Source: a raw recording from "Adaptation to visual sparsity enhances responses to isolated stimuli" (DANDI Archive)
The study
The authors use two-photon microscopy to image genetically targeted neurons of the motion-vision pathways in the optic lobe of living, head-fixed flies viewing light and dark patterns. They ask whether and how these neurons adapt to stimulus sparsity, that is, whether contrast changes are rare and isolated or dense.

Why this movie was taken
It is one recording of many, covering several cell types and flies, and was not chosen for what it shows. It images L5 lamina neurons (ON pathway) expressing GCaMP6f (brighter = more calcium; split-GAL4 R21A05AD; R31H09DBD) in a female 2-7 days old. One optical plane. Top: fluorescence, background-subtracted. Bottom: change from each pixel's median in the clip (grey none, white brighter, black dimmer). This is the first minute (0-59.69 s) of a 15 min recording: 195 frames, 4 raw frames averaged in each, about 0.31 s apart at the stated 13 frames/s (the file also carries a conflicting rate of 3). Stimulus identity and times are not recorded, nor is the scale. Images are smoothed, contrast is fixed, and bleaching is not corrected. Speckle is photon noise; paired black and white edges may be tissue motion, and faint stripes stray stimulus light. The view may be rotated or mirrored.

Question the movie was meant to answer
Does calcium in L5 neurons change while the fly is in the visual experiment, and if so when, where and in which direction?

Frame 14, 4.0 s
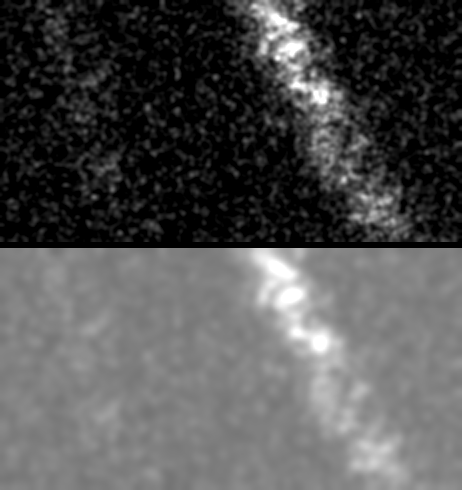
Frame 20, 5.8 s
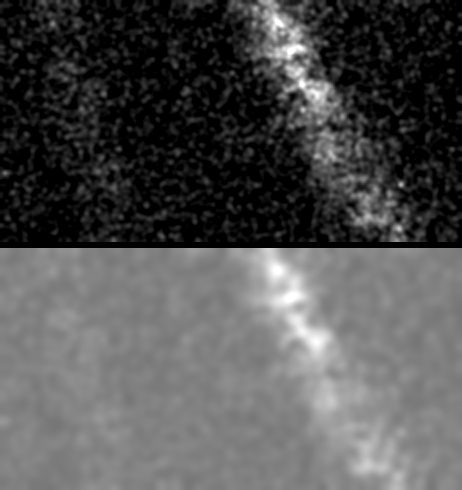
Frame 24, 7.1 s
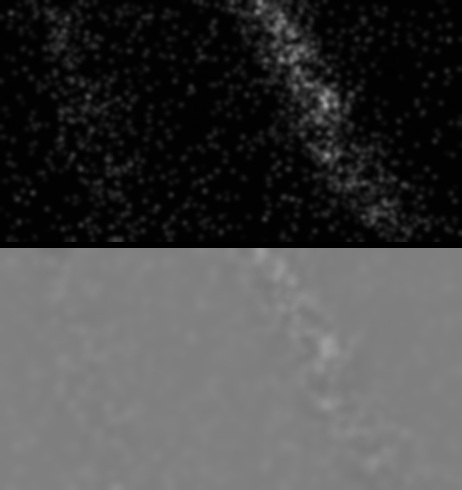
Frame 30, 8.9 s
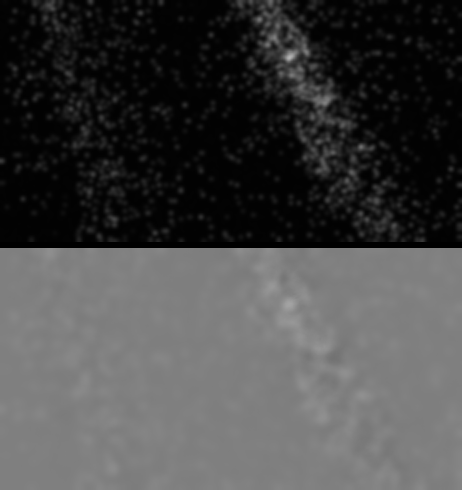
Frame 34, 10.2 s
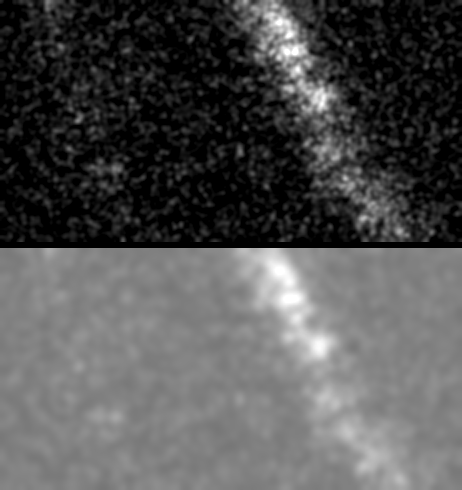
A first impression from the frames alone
The second L5 arbor layer is nearly silent to the bright 2 s pulses but strongly driven in two of the later sweeps. In the pulse block (4.0, 5.8, 12.0, 14.2 s) the main band is near the display maximum while the second layer shows only faint patches. At 27.1 s it rivals the main band, at about five times its median. It is strong again at 39.1-39.7 s and only moderate at 47.7 and 55.1 s, when the main band is very bright. A fixed difference in expression, focus or collection should give a constant ratio, so the ratio depends on stimulus or arbor. If the pulses are full-field (inferred from leaked light and near-synchrony), surround or feedback inhibition may suppress this arbor, or calcium in M1-M2 and M5 may be regulated separately within L5.

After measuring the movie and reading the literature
Flashes drive one L5 layer relatively less
In two of two testable flies, the fainter of two layers of L5 visual-neuron branches answered each of seven whole-screen flashes less, relative to the brighter layer, than each of four later events, but the two layers were viewing different parts of the scene, so this may be a matter of position and not of the layer.

The test this claim most needs, both arbors of the same L5 cell under a known stimulus, cannot be run: single cells are not resolved and the stimuli are unrecorded. The closest runnable test, comparing columns at matched positions, speaks partly against a layer effect.

What is seen. L5 neurons arborise in more than one medulla layer (established knowledge); the movie shows a bright band and a faint one, layers not identified. Seven early pulses carry a light leak and are probably full-field flashes. The faint layer answers 7 of 7, so it is not nearly silent, and it answers 4 of 4 later events with similar strength, not two. The striking ratios at 27.1 and 39.4 s are inflated by timing: in 2 of 2 L5 flies the faint layer leads in the first sweep and lags in the second. The two bands therefore probably contain displaced columns: in this fly 6 of 6 faint-layer segments fall outside the position range of the main band.

A difference remains. At each layer's own peak, the faint/main ratio is 0.137 in flashes and 0.240 in sweeps, with all 4 sweeps above all 7 flashes. It holds in 18 of 18 choices of region and leak strip (1.62-1.82 fold). The other L5 fly gives 1.31-1.40 fold, also 18 of 18.

What goes against a layer effect. In the second fly the area ratio does not rise (0.129 to 0.121), the baseline drifts, and 3 of 4 level-matched segments show no larger response in sweeps. Along the main band alone the sweep/flash gain varies from 1.24 to 2.53, and in the second fly 2 of 6 faint-layer segments fall within the main band's range. Tm3 exceeds its flash ratio in 2 of 4 sweeps. Against the position account, the gain gradient along the main band has opposite signs in the two flies.

Processing. Averaging four raw frames, a single plane, per-frame background subtraction and clipping could each distort ratios. Windowed means, unclipped pixels and both leak strips keep the difference, so processing alone is unlikely to make it. The single plane, however, makes the column mismatch, and the one-minute excerpt shows each sweep once, always after the flashes, so order and stimulus are confounded.

Untested: cause and mechanism. I put column position at about 55%, a layer-specific effect at 20%, nonlinearity or kinetics at 15%. The nearest paper opened, PMC13211874, reports layer-dependent flash responses in C2/C3, which contact L5. What is left as possibly new is a stimulus-dependent layer ratio in L5, in two flies. The full source paper was not available.

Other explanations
1. Layer-specific calcium or inhibition within L5 cells (about 20%): allowed, since all 6 second-layer segments in this fly have sweep/flash gain of 2.42 or more and 11 of 12 main segments have less; C2/C3 feedback onto L5 is a candidate. Against: different columns, overlap of gains in the other fly, no area effect there. Mechanism untested.
2. Indicator nonlinearity, saturation, clipping or kinetics at 0.31 s sampling (about 15%): never-clipped pixels and matched-level comparison go against it in this fly. In rec_16123666, of the four segments with a sweep at a main-band level within the flash range, 1 of 4 shows a larger second-layer response and 3 of 4 do not, so it is not excluded there.
3. Light leak or per-frame background subtraction: ratio difference survives either leak strip; residual leak would work the other way. Unlikely.
4. Scatter from the main band: peak times differ in sweeps 1 and 2; unlikely in those.
5. Adaptation over the flash train: the first flash already has a low ratio (0.114); unlikely, though flashes always precede sweeps, so order is not controlled.
6. Focus drift or motion (about 5-10%): not measured directly; the signal returns to baseline between sweeps here, but drift is seen in rec_16123666.

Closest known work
Nearest, opened at search terms: PMC13211874. C2 and C3 GABAergic feedback neurons contact L5, and their own full-field flash responses are larger in M1 than in other medulla layers. Same: layer-dependent calcium amplitude in columnar neurons. Differs: C2/C3, not L5, and no flash-against-sweep layer ratio in the passages read. Left as possibly new: a stimulus-dependent layer ratio in L5, in 2 flies, confounded with column position.
PMC10256145 (opened at search terms): surround changes amplitude and time-course of fly visual interneurons; supports the position/surround rival; no L5 hit.
PMC8967382 (opened at search terms): L1 terminals in M1 to moving ON edges; no L5 hit.
PMC5435463 (opened at L5 passages): wiring L1-L5-Mi4-T4; no physiology of L5 layers.
PMC7485980 (opened at L5 passages): possible 5-HT7 in L5, reciprocal L1-L5 synapses in M1 and M5; no L5 layer physiology in passages read.

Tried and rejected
Same-frame ratios (timing); weak sweeps at 47.7 and 55.1 s (off-peak frames); clipping (never-clipped pixels); region and leak-strip choice (18 of 18); static nonlinearity (against it here, not excluded in the other fly). Position gradient along the main band: r=0.63 and -0.61, opposite signs in the two flies, inconclusive. Correction to my first draft: flash lags reach 0.14 s, with one at 0.64 s, and its timing sentence was garbled. The exact chance of 4 sweeps all exceeding 7 flashes is 0.003 per fly, but events are blocked in time, so it is not a proper p value.

